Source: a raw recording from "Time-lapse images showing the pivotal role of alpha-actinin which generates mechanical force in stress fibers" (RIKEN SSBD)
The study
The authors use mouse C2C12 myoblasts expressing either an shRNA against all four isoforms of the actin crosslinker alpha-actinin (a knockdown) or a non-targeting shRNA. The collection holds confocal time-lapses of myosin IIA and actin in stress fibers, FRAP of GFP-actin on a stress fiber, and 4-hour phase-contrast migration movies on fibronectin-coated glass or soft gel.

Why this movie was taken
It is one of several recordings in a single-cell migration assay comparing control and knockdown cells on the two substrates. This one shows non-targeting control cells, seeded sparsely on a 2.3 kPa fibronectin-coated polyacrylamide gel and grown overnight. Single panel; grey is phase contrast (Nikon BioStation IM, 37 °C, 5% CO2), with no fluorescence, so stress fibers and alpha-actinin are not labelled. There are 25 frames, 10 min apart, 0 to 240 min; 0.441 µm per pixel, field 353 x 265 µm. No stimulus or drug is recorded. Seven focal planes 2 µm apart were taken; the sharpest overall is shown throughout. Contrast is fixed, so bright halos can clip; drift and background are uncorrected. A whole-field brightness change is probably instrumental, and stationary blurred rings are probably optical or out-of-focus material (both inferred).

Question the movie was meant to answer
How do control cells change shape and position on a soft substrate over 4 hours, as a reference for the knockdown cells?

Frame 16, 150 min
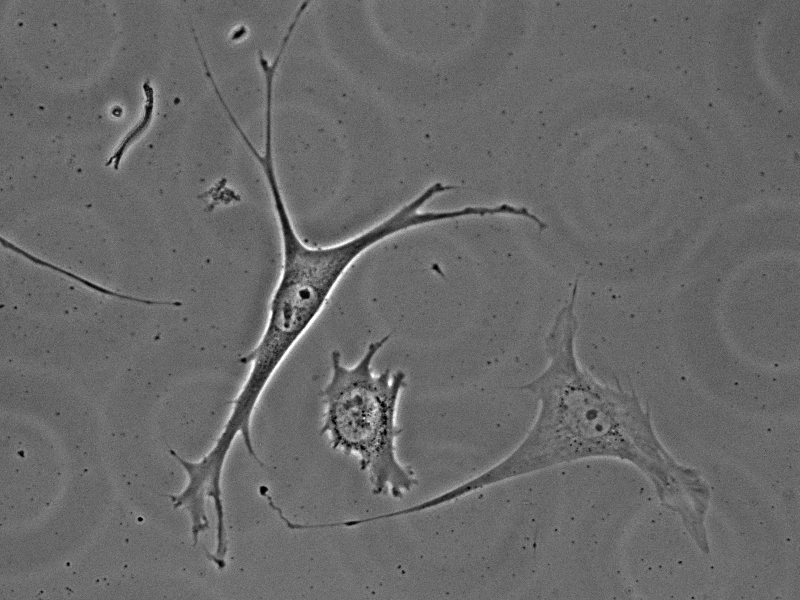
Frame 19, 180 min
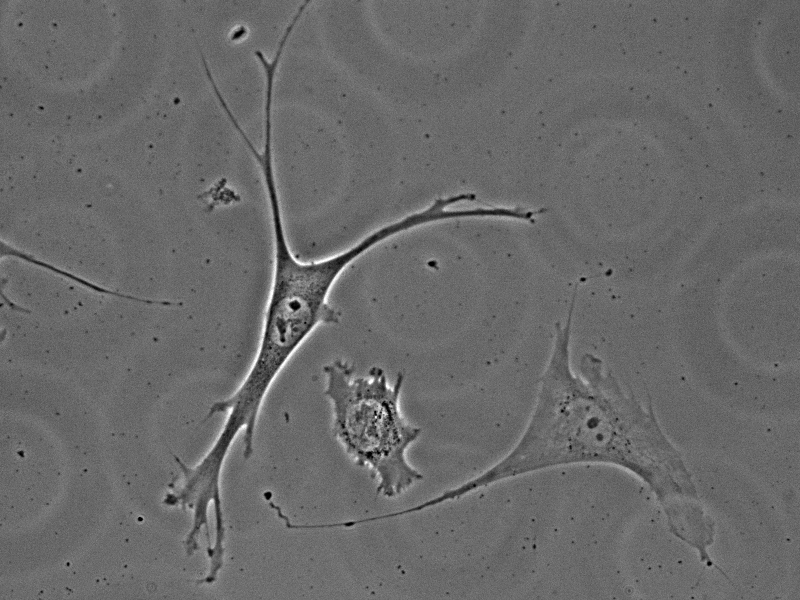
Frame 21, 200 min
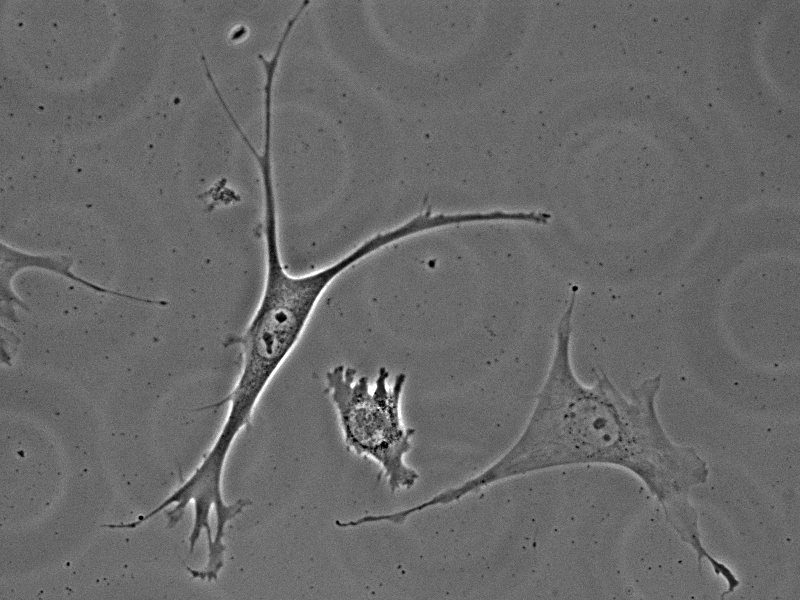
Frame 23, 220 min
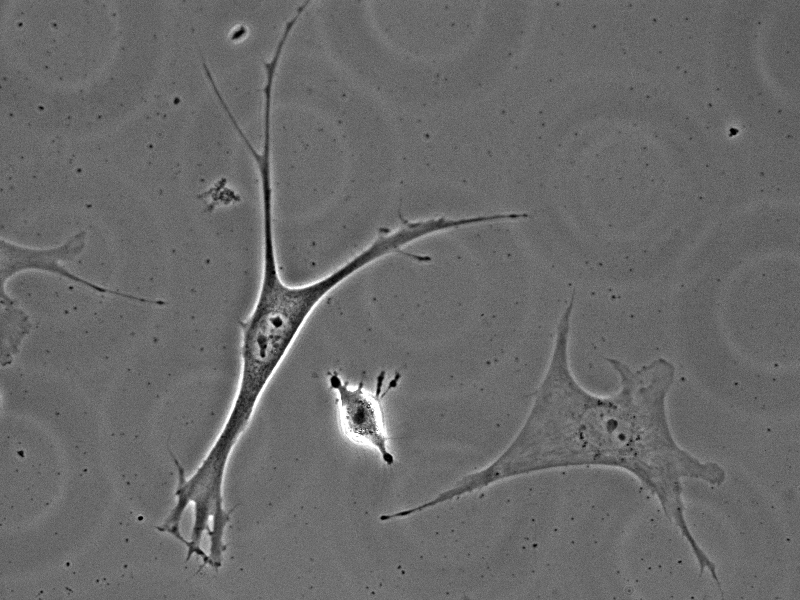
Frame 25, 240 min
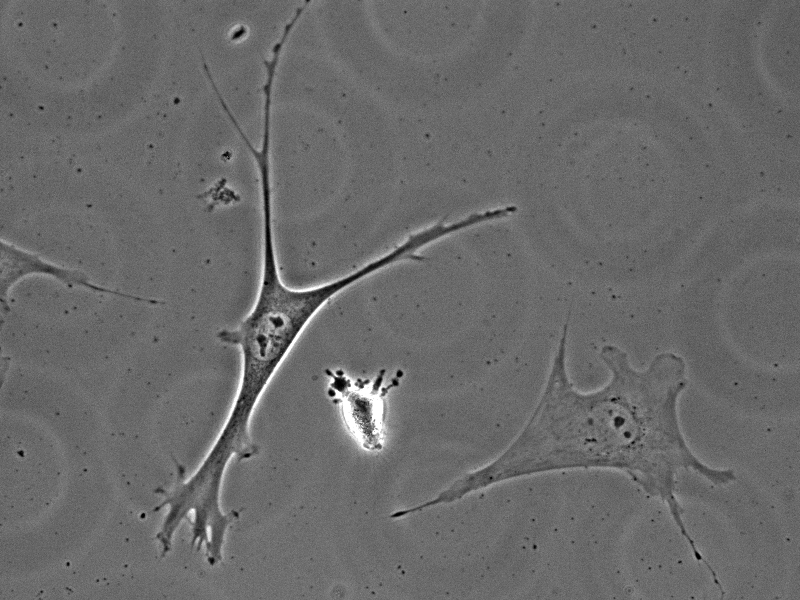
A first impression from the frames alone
The side arm regains a link to its abandoned material about 100 min after losing visible contact. Frames: the merged remnant sits alone on the gel, then at 210 min a thin thread runs from the arm exactly to it. By 220 min it forms the end of a side process, which later shortens. Inference: the cell may be following adhesive material it left, or an unresolved membrane tether may have linked them throughout and then been refilled. The second option would mean that arms which look severed are not. Chance contact is also possible.

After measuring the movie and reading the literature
A cell regains a piece it seemingly shed
In one movie, a crawling muscle-precursor cell lost visible contact with the remains of two thin branches, which merged into one ball on the gel, and about 100 minutes later the same cell linked up with the ball and the link shortened; whether a hidden thread joined them throughout is not settled.

The tests that would decide the cause, a membrane dye during the gap and cutting the presumed thread, cannot be run on this recording, and process directions were not scored against inert specks. What follows separates what is seen from what is inferred.

Seen: near 100 min a control cell pulls away from two side branches, then hanging on threads that converge at the cell edge. At 110 min they are two dark beads on bare gel. The beads draw together along a visible thread and merge by 150-160 min. The merged body, about 9 square microns, stays 17-20 microns from the remaining arm until, at 210 min, a clear thread joins them; the process then shortens and pales, and the old site is empty. Entry of material into the cell is inferred.

Count: across six movies I identified six pieces that lost, or nearly lost, visible contact. Three were regained, one was not in the 40 min left, and two separated only in the last frame. One of the three regains was a near-loss lasting a single frame. Regain thus occurs but is not the rule, and events were chosen by eye.

Cause, untested: a hidden thread is the leading idea at about even odds. A faint line leaves the remnant toward the cell side at 160 and 170 min, and over a long search range its angle turns smoothly into that of the later link. A control cell shows a thread fading almost to nothing and returning on nearly the same line. Against this, no line is found at 140 min, short-range angles disagree at 190-200 min, an unrestricted search mostly points elsewhere, and the line is never traced to the arm. A large knockdown piece regained after about 70 min may be a true reunion; it was not tested for a thread.

Could processing have produced it? Not the separation and relinking: the field is stable, one focal plane is used throughout, and the structures are far above noise. It could affect the thread question. Only one of seven planes is shown, so a thread above or below it would be missed; ten-minute sampling could hide brief contacts; the remnant clips to black. My subtraction of a median over frames 12-21 can weaken a lasting line or create a false one, and its mask edge lies inside the measured range, although the frame-17 line is also visible unsubtracted. The p values are uncorrected.

Nearest opened paper: PMC7617726 describes branched retraction fibres that swell and bead. What may be new is only regain by the same cell after a long visible gap; the search was limited and the source paper was not read.

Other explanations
1. True severing, then re-contact by a process from the arm or from the fragment (about 30%). For: no line at 140 min; a dark bud on the arm-facing side of the remnant at frame 21, before the link. In the knockdown movie a piece (52 falling to 36 um2) with no visible thread from frame 10 rounds, moves from x=123 to 152, elongates toward the cell and is met at frame 17; motility and a tether both fit, and no thread test was run there. Against: the faint line at 160-170 min in the main movie.
2. The arm followed adhesive residue with no membrane link (about 12%). For: the piece lies on ground the cell had occupied. Against: the link meets the arm near x395, y250, not at the old root (353, 276). Not otherwise tested.
3. Chance contact (about 8%). For: the arm itself moved toward the remnant (20.0 to 15.1 um, frames 18-22), and in 0207_8 a piece near a spreading cell was not regained, so regain is not the rule. No rate against inert specks was measured.
4. Imaging or processing artefact as the cause of the severing and relinking: under 1%. As the cause of the faint gap line: possible, see the full report.

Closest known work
Nearest opened: PMC7617726 (passages). Same: retraction fibres are branched membrane tubes about 100 nm thick and tens of microns long, with swellings, and broken fibres pearl into beads. Differs: there material is released or taken up by recipient cells; the passages read do not describe the parent regaining a piece. Left as possibly new: only the regain by the same cell of a piece about 9 um2 in area after a long visible gap.
PMC11347286 (opened at passages): same cells and gels, different subject.
PMC11081009 (not opened; abstract opening): retraction fibres are left by retracting protrusions; title argues migrasomes are not extracellular vesicles.
PMC4167701 (not opened; abstract opening): filopodia adhesions mature as the lamellipodium advances, on glass or soft gel; not about reclaimed remnants.

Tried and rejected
Two line-search nulls were unusable: one contaminated by cells and specks, under which none of the gap frames was significant (p 0.09-0.91), and one run without output. A check replaced them with cell-free nulls. The unrestricted search in a check did not favour the cell side in most gap frames. Absorption from the frame-25 drop in darkness is not claimed. Control versus knockdown rates were not compared: too few events. Not run: directions against inert specks, a thread test in the knockdown event, a complete blind census.

